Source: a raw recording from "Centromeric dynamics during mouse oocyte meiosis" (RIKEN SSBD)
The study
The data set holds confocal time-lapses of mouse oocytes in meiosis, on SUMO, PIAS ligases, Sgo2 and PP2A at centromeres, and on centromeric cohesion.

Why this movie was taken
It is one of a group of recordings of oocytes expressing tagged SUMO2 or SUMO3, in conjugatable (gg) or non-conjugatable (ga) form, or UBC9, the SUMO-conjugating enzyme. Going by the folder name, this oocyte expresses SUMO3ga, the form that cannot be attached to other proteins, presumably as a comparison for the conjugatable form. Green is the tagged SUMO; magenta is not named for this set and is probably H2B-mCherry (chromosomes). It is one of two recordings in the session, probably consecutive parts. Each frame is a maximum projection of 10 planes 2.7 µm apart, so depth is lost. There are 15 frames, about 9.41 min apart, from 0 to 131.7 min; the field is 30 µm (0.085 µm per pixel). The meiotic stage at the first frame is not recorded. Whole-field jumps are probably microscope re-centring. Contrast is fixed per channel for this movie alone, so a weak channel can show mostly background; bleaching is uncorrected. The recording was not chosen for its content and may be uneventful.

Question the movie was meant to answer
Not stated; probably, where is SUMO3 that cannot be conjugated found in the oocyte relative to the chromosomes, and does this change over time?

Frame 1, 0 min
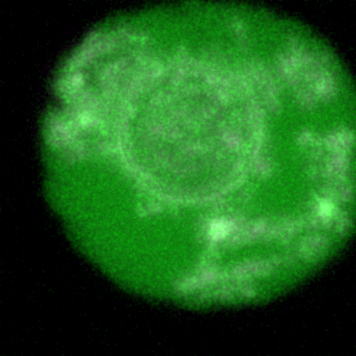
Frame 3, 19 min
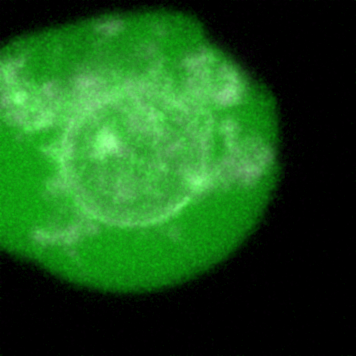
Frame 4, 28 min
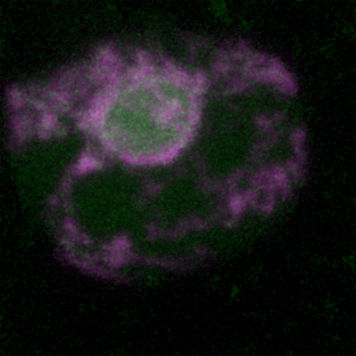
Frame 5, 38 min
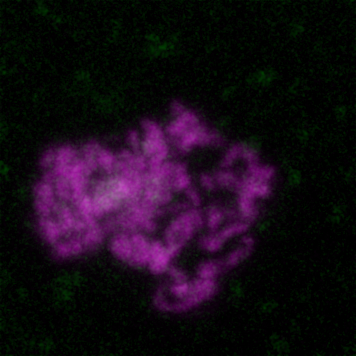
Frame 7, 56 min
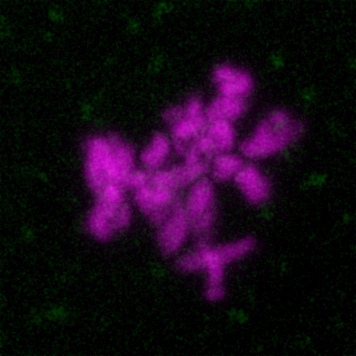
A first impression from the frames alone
The nucleolus keeps SUMO3ga after the nucleoplasm has emptied, then loses it within one interval. Seen: at 28 min the nucleoplasm has lost roughly 85% of its tag, but the shrinking nucleolus (about 12 to 8 µm) is the brightest tag site. By 38 min only an elongated trace remains inside the densest chromatin. The summary records the same retention in a second SUMO3ga oocyte of this data set. Established: this form cannot be conjugated, so covalent attachment should not hold it there. Inference: the nucleolus either binds SUMO non-covalently or is a dense phase that releases protein slowly until it dissolves, so its tag would report nucleolar disassembly.

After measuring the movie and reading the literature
Egg-cell nucleolus briefly keeps tagged protein after nuclear breakdown
In two of two mouse egg cells filmed through the opening of the nucleus, a tagged SUMO protein that should not be attachable to other proteins had left the nuclear fluid but still filled the shrinking nucleolus in the first frame afterwards, and was mostly gone nine minutes later; why it stays longer is untested.

The deciding tests (free fluorescent protein, a SIM-surface mutant, FRAP, single planes) are not in this data set, so the cause is untested. What is seen is solid but small: 2 of 2 SUMO3ga oocytes filmed through breakdown, 3 of 3 nucleoli.

The mouse oocyte's nucleolus is a dense ball wrapped in heterochromatin. In the main oocyte the nucleoplasm loses about 86% of its tag between 19 and 28 min. At 28 min the nucleolus is still a filled disc, about four times its surroundings, inside a shell of chromatin, and its diameter has fallen from about 11-12 to 7-8 µm. One frame later the excess is down about 83%. A trace remains on the brightest chromatin and may be a chromocentre. In the second oocyte both nucleoli are filled in the same way, at 1.5-1.7 times chromatin of equal magenta, against 1.9 in the first.

Several measurements limit the claim. Chromatin keeps tag too and loses it over the same frames. Green follows magenta inside two of the three cores, so overlying chromatin adds to the projected signal. A chromocentre outshines the nucleoli in the second oocyte. No enrichment is measurable before breakdown. Breakdown is dated only to within 9.4 min, so the length of retention is unknown. Could projection have made it? It inflates the value, but a shell alone would not give a flat disc, and leak is excluded by the decaying slope.

In one oocyte the nucleolus stayed about three times above what free exchange at its earlier ratio predicts, so something is slowly released, concentrated by shrinkage or held. One UBC9 oocyte shows a weaker, irregular excess over its collapsing nucleolus and in the hole left a frame later. This suggests retention is not unique to SUMO3ga, but UBC9 binds SUMO and is no neutral control. Conjugatable forms could not be compared.

The nearest paper I opened, a review, already says that the mouse karyosphere interior stays closed to cytoplasmic proteins when the envelope is leaky, and that the body persists for a while (PMC11503394). What is left as new is a SUMO protein kept in, seen live. I put 55% on slow release from a dense, wrapped body, 18% on specific binding and 12% on plain diffusion lag. The source paper was not found, and Figure S1C may show this stage. The observation is real, its cause is open, and its interest is modest.

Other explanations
1. Non-covalent (SIM-type) binding of SUMO3ga in the nucleolus, about 18%. For: conjugation should be blocked; the excess over chromatin is larger for SUMO3ga (1.5-1.9 times) than for UBC9 (about 1.2) (with UBC9 discs). Against: no enrichment seen before breakdown; some UBC9 retention. GFP-SUMO-1 without Gly-Gly is absent from damage-induced nucleolar bodies (PMC5459497), but that is another paralogue and structure.
2. Ordinary diffusion lag: frame 4 fell soon after breakdown and no special barrier is needed, about 12%. For: breakdown time unknown within 9.4 min. Against: the much larger nucleoplasm has already emptied; the UBC9 hole keeps green a frame later.
3. Residual conjugation or E1/E2 complexes, about 8%. For: chromocentres also carry tag. Against: none direct; the mutation is known only from the folder name.
4. Overlying chromatin in projection, or magenta leak, about 5%. For: core green-magenta correlation in 2 of 3 nucleoli. Against: flat disc inside a shell, excess over equal-magenta chromatin in 3 of 3, and a slope that falls about 38-fold, so leak is at most 0.013.
5. Display scaling, bleaching or focus, about 2%. Against: within-frame contrast, repeated in L8.
Frame-5 trace: nucleolar remnant or chromocentre, about equally likely.

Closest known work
Nearest: PMC11503394 (opened in passages), review of the mouse oocyte karyosphere. Same: the body persists for a while through breakdown, and its interior does not exchange freely; heterochromatin is called a barrier. Differs: fixed cells, cytoskeletal and lamina proteins kept out. Left as new: a SUMO protein kept in while the nucleoplasm empties, seen live, in 2 oocytes.
PMC8082495 (opened in passages): live fibrillarin-GFP in the GV nucleolus; the passages read do not follow it through breakdown.
PMC4616058 (opened in passages): SENP3 in mouse oocytes lies in the nucleus outside the nucleolus; the protease, not SUMO; fixed.
PMC5459497 (opened in passages): GFP-SUMO-1 without Gly-Gly absent from damage-induced nucleolar bodies; somatic cells.
PMC8823707 (not opened, abstract): nucleolar processing factors leave chromatin early in prophase of chicken cells.
PMC3322456 (recalled id for a paper on the SUMO pathway in mouse oocyte maturation): not in the open collection, unread.

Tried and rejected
- Rim-only signal: rejected by radial profiles, though overlying chromatin contributes.
- Magenta leak: rejected by the decay of the green-magenta slope.
- Nucleolar enrichment before breakdown: looked for, not measurable in projection.
- UBC9 as a clean negative or a clean positive: neither. It loses about 89% of its low-chromatin signal (0.358 to 0.040) and has a similar chromatin slope (0.50 against 0.49 and 0.41), but its nucleolus has already collapsed.
- Conjugatable forms as comparison: those movies start in prometaphase, as does SUMO3ga L11.
- Residual map as sole proof in L8: rejected, since chromatin-poor pockets score nearly as high; radial profiles and the chromatin line carry the claim.
- Frame-5 trace as nucleolar: not proven.

